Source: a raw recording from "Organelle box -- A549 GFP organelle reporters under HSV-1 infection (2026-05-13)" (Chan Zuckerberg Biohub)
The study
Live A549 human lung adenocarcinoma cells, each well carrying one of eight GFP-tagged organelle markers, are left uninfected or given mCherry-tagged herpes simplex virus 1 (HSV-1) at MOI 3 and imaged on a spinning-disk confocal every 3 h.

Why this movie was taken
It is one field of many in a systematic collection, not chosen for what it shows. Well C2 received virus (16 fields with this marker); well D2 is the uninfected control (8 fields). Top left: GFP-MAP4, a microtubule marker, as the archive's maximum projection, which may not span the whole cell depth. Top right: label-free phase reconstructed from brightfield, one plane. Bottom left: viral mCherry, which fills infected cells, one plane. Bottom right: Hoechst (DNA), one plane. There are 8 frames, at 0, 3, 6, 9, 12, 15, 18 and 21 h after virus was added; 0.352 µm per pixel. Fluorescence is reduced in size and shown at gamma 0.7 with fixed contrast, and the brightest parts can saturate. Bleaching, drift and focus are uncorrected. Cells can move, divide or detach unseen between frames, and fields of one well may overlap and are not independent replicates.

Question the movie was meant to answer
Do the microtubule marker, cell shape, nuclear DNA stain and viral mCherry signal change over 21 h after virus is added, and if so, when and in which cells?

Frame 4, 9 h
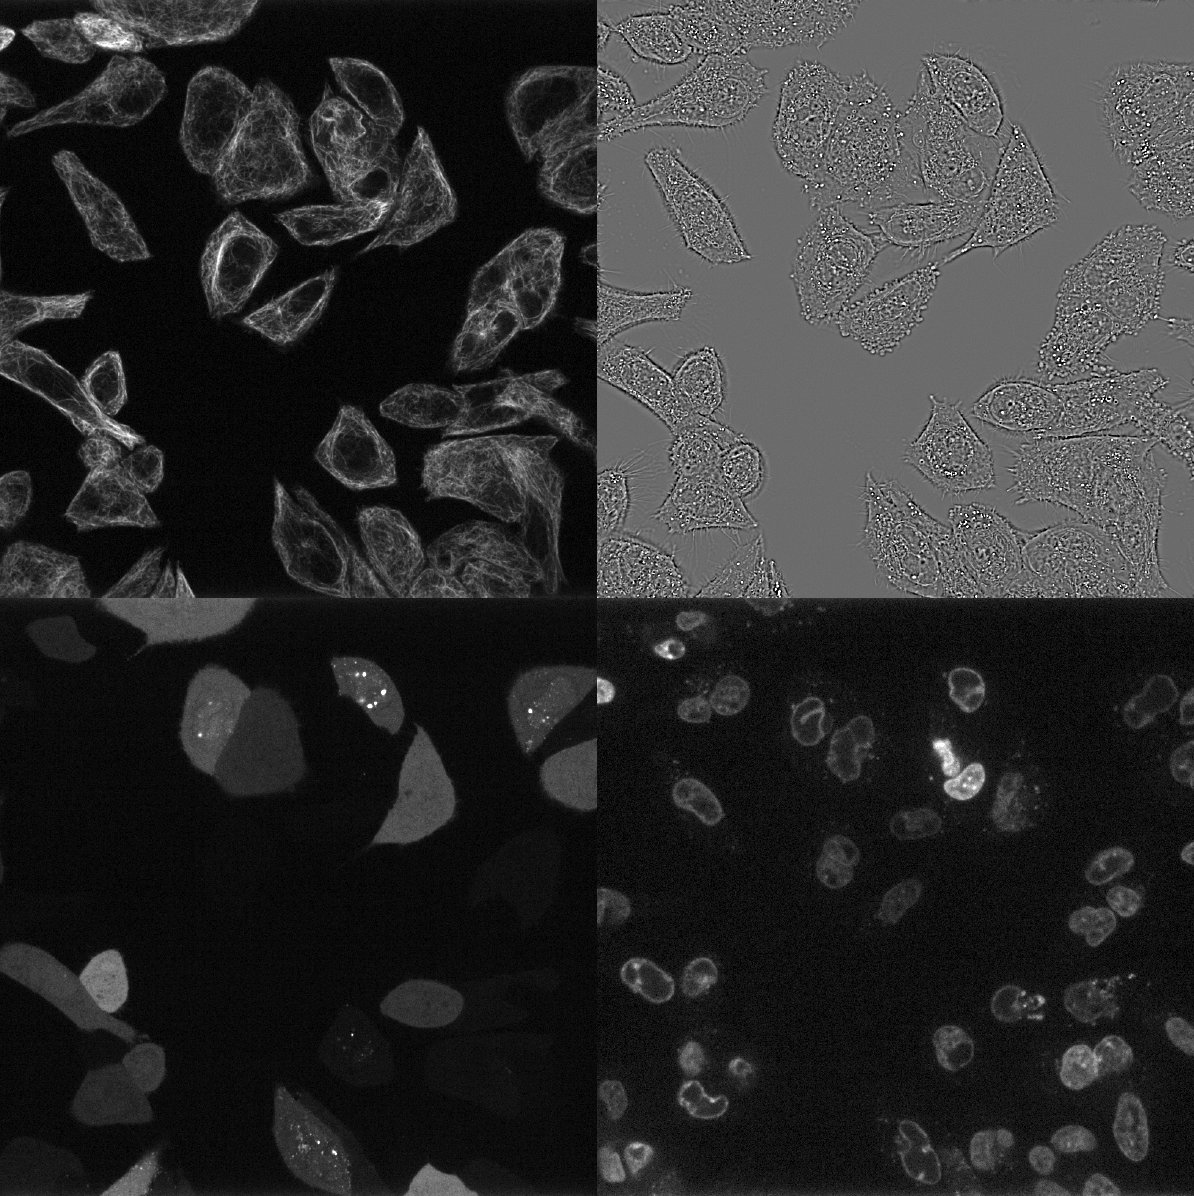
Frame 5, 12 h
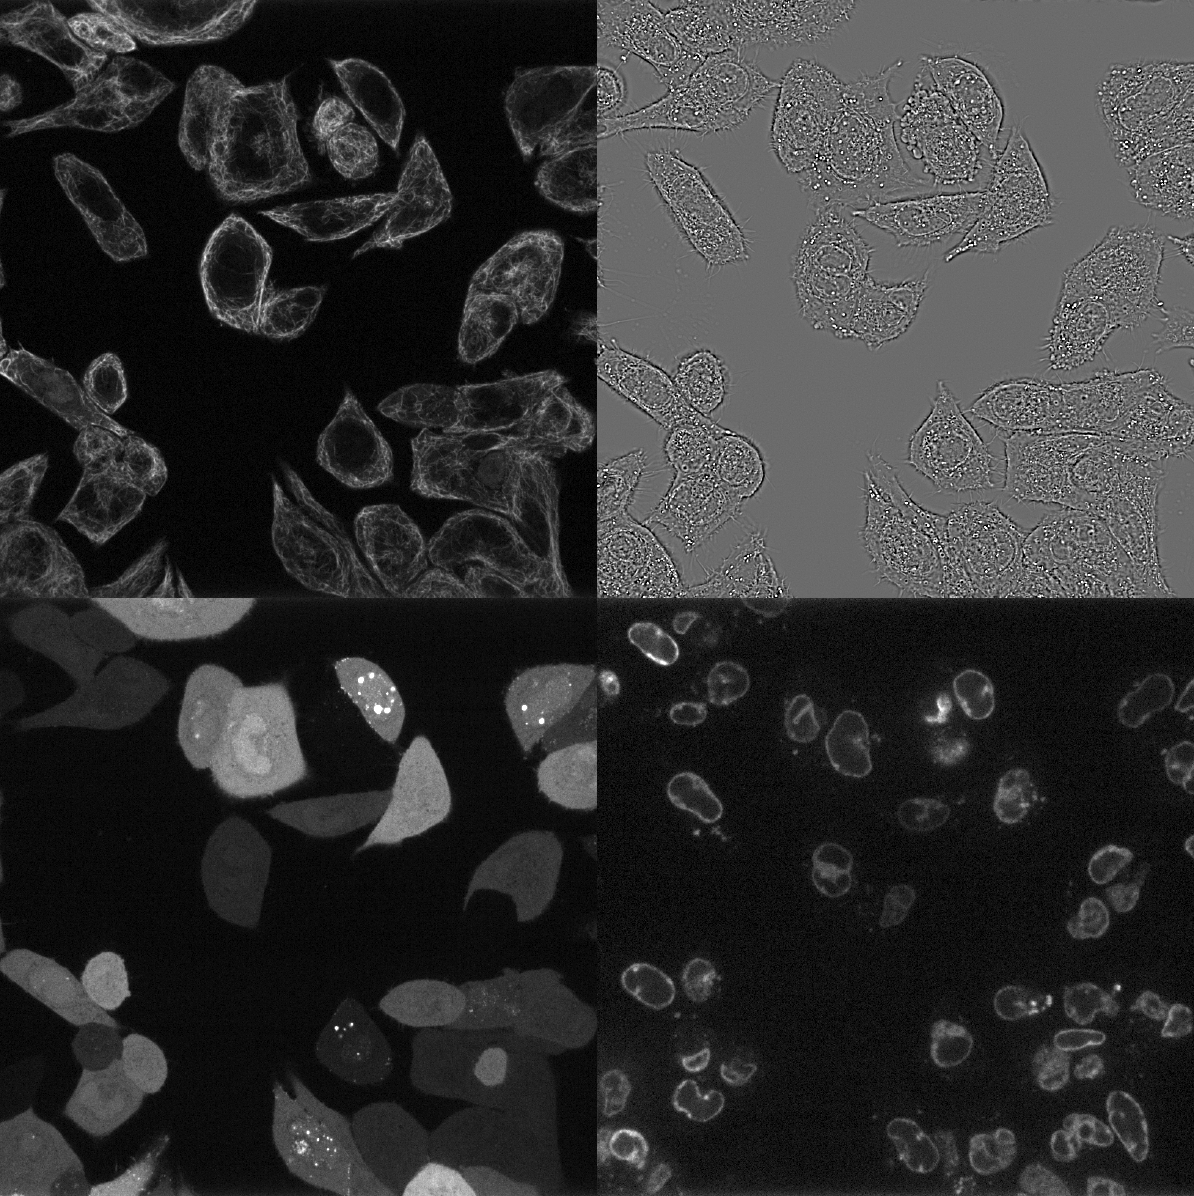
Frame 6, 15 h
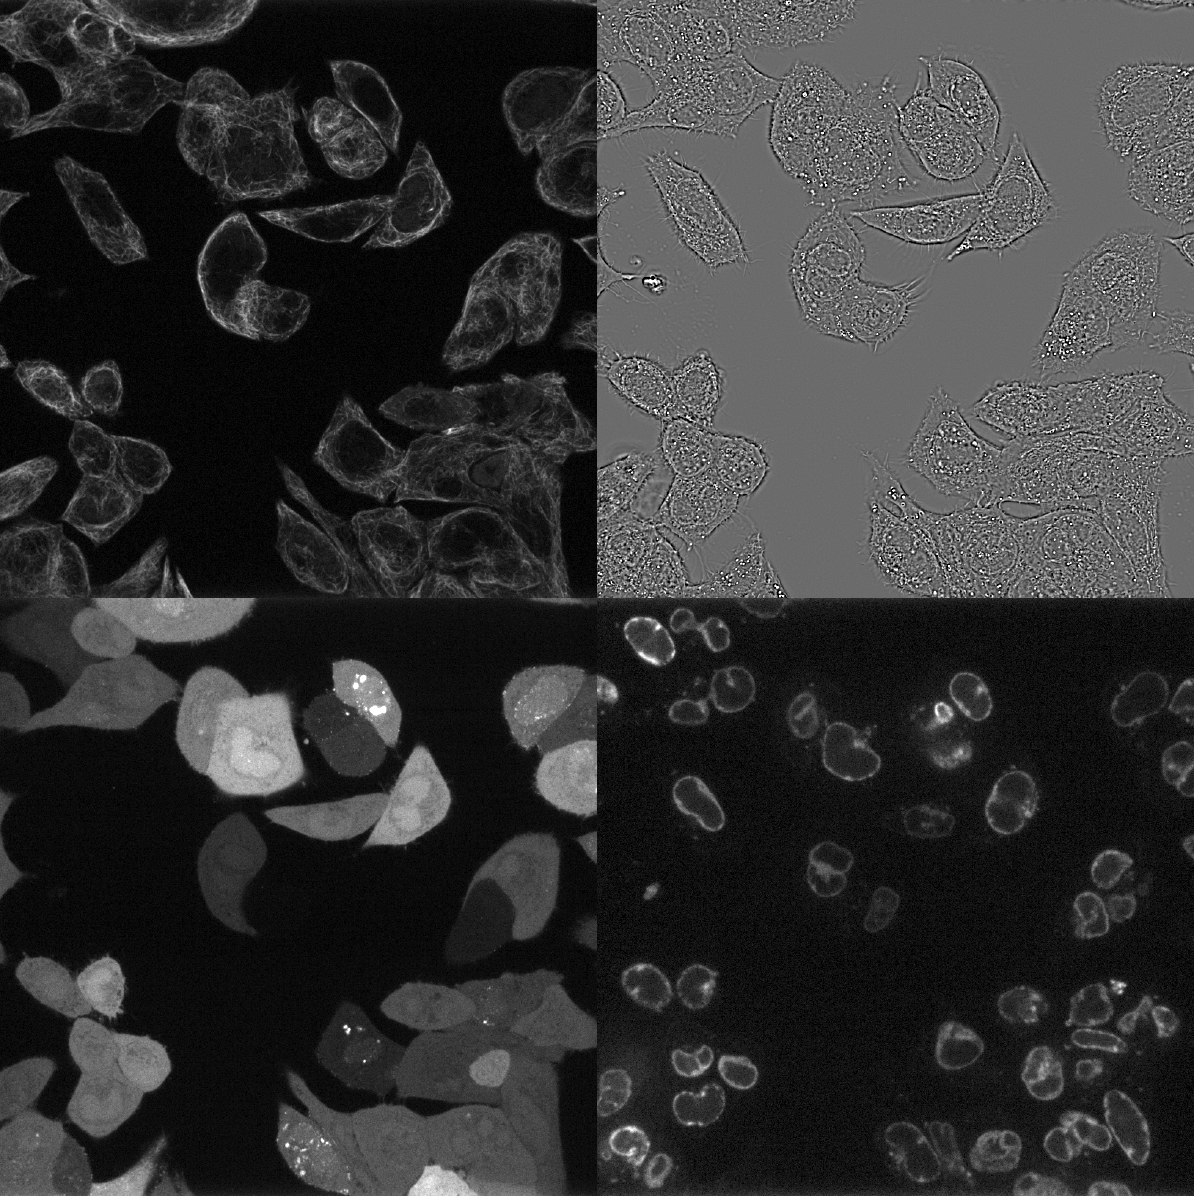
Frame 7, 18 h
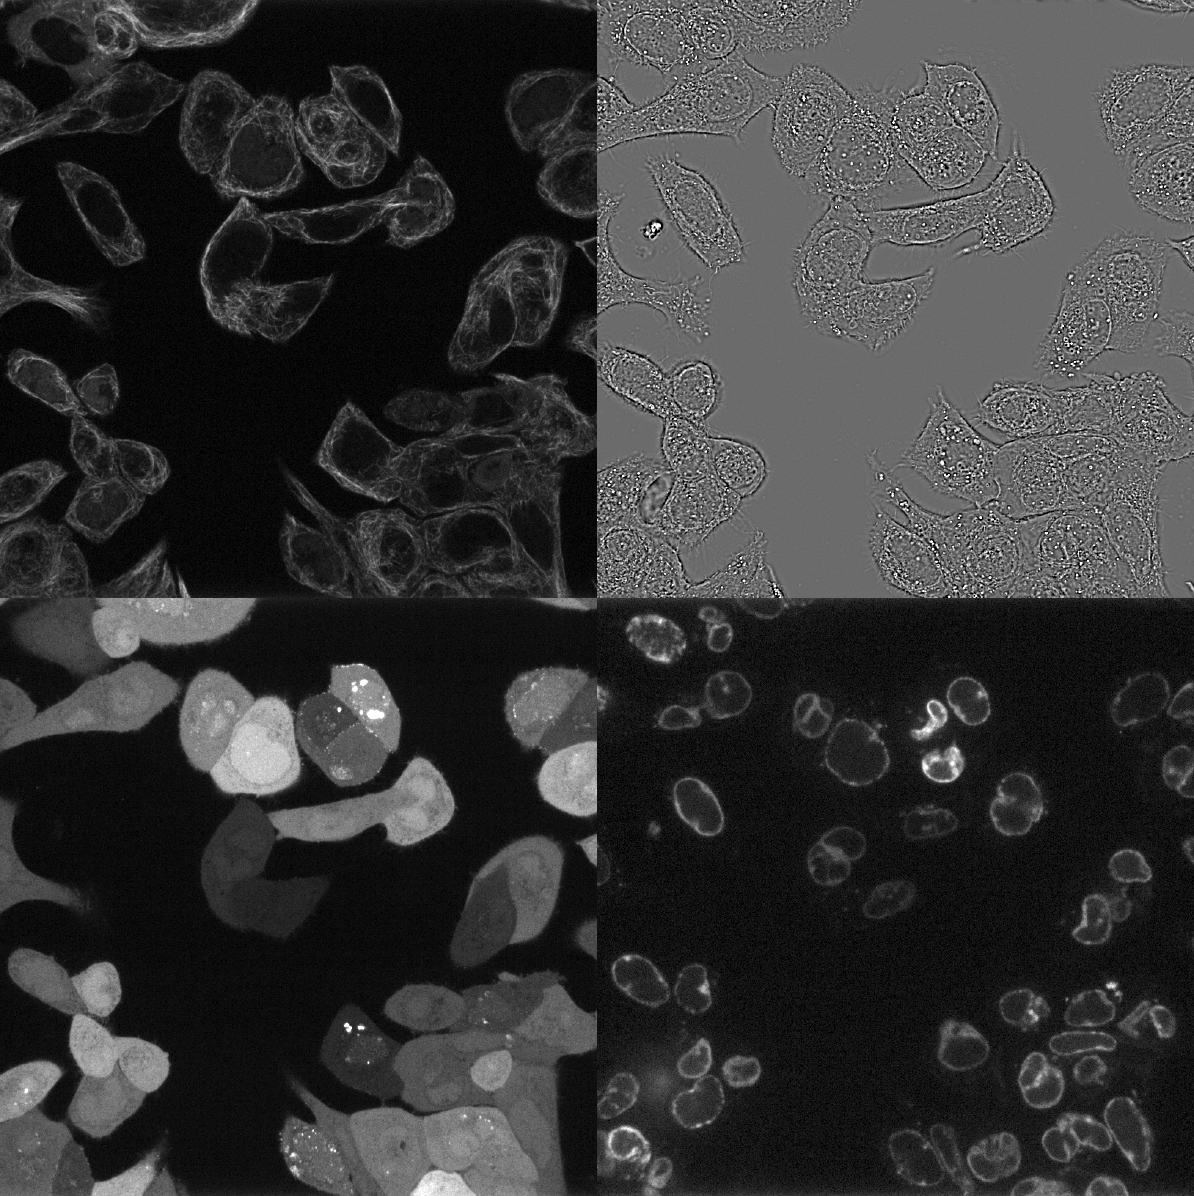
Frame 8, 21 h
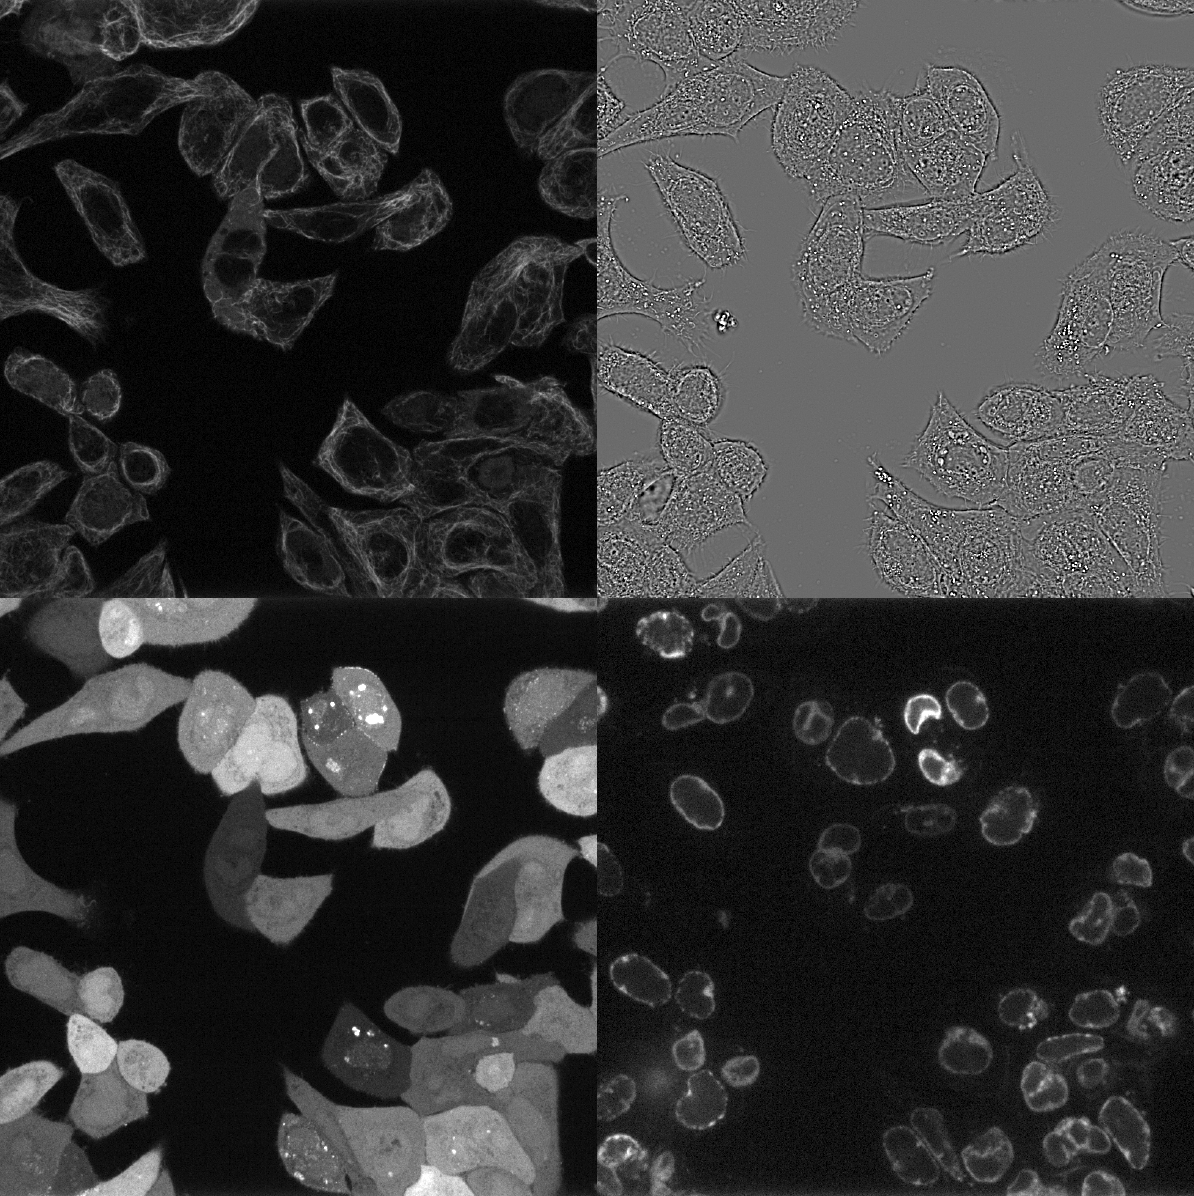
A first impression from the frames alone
Microtubule filaments give way to diffuse MAP4 in cells with little viral mCherry. Seen: MAP4 changes from filaments or edge bundles to an even haze that leaves the nuclei dark. Both cells are dim in mCherry, while much brighter cells keep filaments. The upper curved cell loses its network between 18 and 21 h. Established: ICP0 can dismantle microtubules in other cells. Inference: the loss does not scale with reporter level, so it may mark a different infection programme, MAP4 release from intact tracks, or cell failure.

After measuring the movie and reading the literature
A few herpes-infected cells abruptly lose MAP4 filaments
In 8 hand-picked herpes-infected lung cells across four fields, the microtubule marker MAP4 stopped outlining filaments and spread evenly through the cytoplasm, at low, middle and high viral signal, while most neighbouring cells kept their filaments.

What cannot be tested here comes first. Only MAP4 is labelled, so loss of microtubules, release of MAP4 and damage cannot be told apart directly, and ICP0's role is inference.

Infected cells in this movie shrink and gather MAP4 filaments at their edges, but most keep visible filaments to 21 h. The two cells the reader named do not. The upper curved cell has edge bundles at 18 h and an even haze at 21 h; texture drops from 0.230 to 0.131 while its touching partner is 0.236. The upper-left cell turns smooth by 18 h, although its measured drop in that step is small (0.172 to 0.161), and by 21 h haze covers its nucleus too.

Across the four infected fields I picked 8 such cells by eye (2, 2, 1 and 3), against 153 segmented regions, which are not exact cells. In two control fields I found none outside rounded or mitotic-looking cells. Each condition is one well.

Dim viral reporter is not a rule. The main-movie cells are at the 12th and 18th percentiles of foreground mCherry at first haze, but the other six range from the 36th to the 96th, and region-wise correlations are near zero or weak.

Is it death? In 5 of 8 cells mCherry rises through the change; in three it is flat around or after it. One field 10 cell stays diffuse from 9 to 21 h while mCherry rises from 109 to 451, so failure is a poor account of that cell. The upper-left cell, with clumped DNA and GFP over the nucleus, looks damaged. The 8 may be more than one event.

Two further cells looked partly diffuse at 15 h and showed more filaments later. That counts against a strictly one-way collapse, or shows that the projection can miss filaments. For the 8, sharp touching neighbours make a projection fault unlikely, but not excluded.

The best account is the known HSV-1 dismantling of microtubules, reached by some cells at different times. The nearest opened paper shows ICP0 is needed for it in synchronised Vero cells, with globular tubulin bodies; live tubulin imaging in fibroblasts found bundling, like the majority here. The record has no paper. What is left as new is modest: a live A549 time course in which diffuse MAP4 appears in a minority, not ordered by reporter level. Tubulin co-imaging with a death dye, scored blind in more wells, would decide it.

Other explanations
1. Cell failure or damage (about 20% for the set; likely for the upper-left cell). For: its Hoechst clumps at 18-21 h, GFP then covers the nucleus, and mCherry is 151 then 161. In the curved cell mCherry is flat (region 89, 92, 98; point 95, 92) and in the field 11 spindle cell it is flat across the switch (184, 184), so 3 of 8 are flat or nearly so around or after the change. Against: 5 of 8 rise during it (field 11 left 158 to 240, field 14 95 to 177, field 10 long-lived 14 to 109, bottom 244 to 395, top small 167 to 274). Only 1 of 8 was followed for 12 h; its mCherry reached 451. No death dye.
2. MAP4 release from intact microtubules (about 10%): only MAP4 is tagged; control mitotic cells show diffuse MAP4. Not testable here.
3. Mitosis-like state (about 3%): controls show mitotic haze and the upper-left nucleus is clumped; but the 8 are attached, without a spindle, most with a nuclear outline.
4. Projection or focus (about 5%): the GFP projection may not span the cell, so filaments outside it could be missed. Touching neighbours are sharp and haze is bright, which makes this unlikely for the 8; it could explain the two cells that looked diffuse at 15 h only.
5. Display, saturation or bleaching: unlikely, because the change is cell by cell.

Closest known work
Nearest: PMC2882321 (opened in passages): ICP0 is necessary and sufficient to disassemble microtubules in Vero cells. Same: network loss in infected cells. Different: fixed, synchronised Vero cells, tubulin stain, globular bodies. It cites Avitabile 1995 (not opened).
PMC7948757 (opened in passages): live SiR-tubulin in HFF, MOI 3, staged reporter virus; microtubules leave the organising centre and bundle around the juxtanuclear region. Resembles the majority here; diffuse late cells were not in the passages read.
PMC5850399 (opened in passages): review; returned passages had nothing on this.
PMC10374626, PMC6570482 (search abstracts only): HSV-1 single-cell heterogeneity.
PMC6743305, PMC4352893 (search abstracts only): MAP4 phosphorylation and microtubules, no virus.
Left as new: the time course in live A549 with MAP4, in a minority of cells, not ordered by reporter level.

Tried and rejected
A first haze detector flagged bright, noise-limited patches, including filamentous control cells. A stricter 21-px window found haze in the main movie and fields 10 and 11, missed the upper-left and field 14 cells, and fired on infected nuclei with diffuse GFP; controls gave at most 115 px in a frame, not all checked against mitotic cells. Fixed disks included background: field 14 did not change between 18 and 21 h (0.174, 0.178), and the long-lived field 10 cell rose back to 0.147 at 21 h by disk but was 0.095 by region mask. Region growing failed for the field 11 spindle cell after 12 h. Segmentation split or merged cells, including the long-lived cell, so no rate is given. The 8 cells were picked by eye without blinding, so absence in controls rests on the same eye.

